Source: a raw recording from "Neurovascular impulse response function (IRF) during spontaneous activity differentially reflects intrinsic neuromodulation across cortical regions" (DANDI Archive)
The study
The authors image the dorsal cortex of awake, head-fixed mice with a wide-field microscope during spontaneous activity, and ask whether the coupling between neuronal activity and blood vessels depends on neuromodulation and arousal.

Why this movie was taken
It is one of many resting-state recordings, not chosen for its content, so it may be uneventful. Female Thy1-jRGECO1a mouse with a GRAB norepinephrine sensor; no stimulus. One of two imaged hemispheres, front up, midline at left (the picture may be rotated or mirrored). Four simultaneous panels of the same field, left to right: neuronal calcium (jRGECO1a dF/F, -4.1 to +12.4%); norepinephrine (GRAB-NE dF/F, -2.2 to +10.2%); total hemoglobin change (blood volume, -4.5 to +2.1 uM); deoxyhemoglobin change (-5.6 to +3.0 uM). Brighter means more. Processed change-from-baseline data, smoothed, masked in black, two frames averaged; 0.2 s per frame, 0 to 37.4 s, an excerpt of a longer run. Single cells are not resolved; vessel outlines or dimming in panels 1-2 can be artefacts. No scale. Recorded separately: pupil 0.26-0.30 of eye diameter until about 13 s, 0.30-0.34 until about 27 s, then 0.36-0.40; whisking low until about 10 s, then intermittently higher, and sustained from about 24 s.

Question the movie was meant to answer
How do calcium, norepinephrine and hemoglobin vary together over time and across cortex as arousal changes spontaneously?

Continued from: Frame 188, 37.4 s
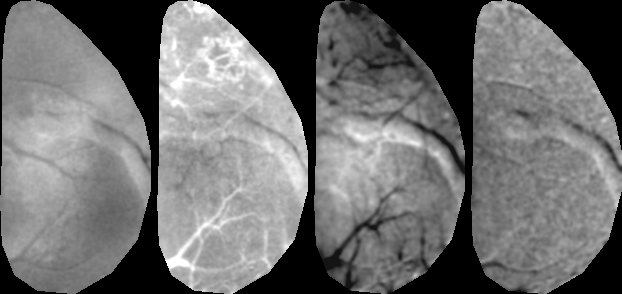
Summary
Cortical neurons, noradrenergic axons and vessels jointly set local blood supply: active neurons call for dilation, while norepinephrine can constrict arterioles. At low arousal, to about 10 s, neurons fired brief lateral and anterior bursts between silences, with norepinephrine low and blood weakly matched.

A medial-central network then fired repeatedly: 11.0-13.4 s with a whisking bout, briefly at 20.4 s, with lulls from 24.6 to 31.6 s, and at 36.2-37.0 s. Bursts grew longer with sustained whisking and a wide pupil, and calcium rose more modestly across the rest of cortex. Hyperemias beginning near 10, 17, 20.4 and 22.8 s covered most of the hemisphere and preceded or ignored local firing, suggesting vasomotion or systemic swings. Deoxyhemoglobin usually followed blood volume in the opposite direction about half a second later, though some abrupt, sharp-edged drops were probably measurement.

GRAB-NE rose to about 4% around 13-16, 20 and 22.4 s, then climbed from 25 s to a sustained 5-8%. Frontal and posterior arterial branches emptied, probably by constriction, while medial-central tissue gained blood about a second after strong firing (26.8-28.8, 31.4-31.8 and 37.4 s).

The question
The movie answers it partly. Norepinephrine followed arousal: the sensor averaged 0.6% in the first 10 s and 6.4% after 29 s, tracking pupil size closely, as noradrenergic axons do across dorsal cortex in other mice [PMC10238096]. Hemoglobin absorption adds vessel-shaped detail, roughly 1% per uM, but cannot explain the rise: medial-central cortex went from 1.1% to 5.7% at the same mean blood volume.

Coupling differed by region. In medial-central cortex blood volume followed calcium by about 0.8-1 s. Frontal cortex lost blood although its calcium also rose, resembling locomotion in other mice, where limb somatosensory cortex gains blood and frontal cortex does not [PMC6893036]. This suggests that local activity and a broad constrictor signal compete.

Whether norepinephrine is that constrictor is not shown. Faster sensor rises and blood losses coincide at zero lag, and near 19.4 and 21.4 s vessels began emptying before the sensor rose. A second run of this mouse shows the same central filling and frontal-posterior depletion while the pupil is wide, but one main arousal increase cannot establish that coupling depends on arousal.

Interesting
1. The medial-central network repeatedly stops at a sharp lateral border, often firing hardest in its anterolateral corner. This may be an area boundary of a body-movement network, perhaps limb and trunk somatosensory cortex with its midline neighbours. I am confident of the recurrence, not the cause. Sensory mapping, atlas registration and thalamic silencing would test it.

2. The posterior arterial tree stays depleted at 37.4 s while its forward end recovers and fine branches nearer the active territory fill. Dilation may act on distal segments without reaching constricted upstream ones, or the two ends may be fed by different parent arteries joined by pial collaterals, as between anterior and middle cerebral arteries in rats [PMC7067739]. I am moderately sure of the pattern, less of the mechanism. Two-photon diameter and flow-direction measurements along the tree, with and without adrenergic blockers, would test it.

3. Several hemisphere-wide hyperemias start before medial-central bursts (near 10 and 23 s). A shared brainstem or autonomic signal could prepare both; breathing is a candidate, since it raises oxygenation across cortex during movement even when neural activity is blocked [PMC6893036]. The order could also be chance. Confidence is low with so few events. Longer recordings with blood pressure, respiration and both hemispheres, tested against shuffled burst times, would decide.

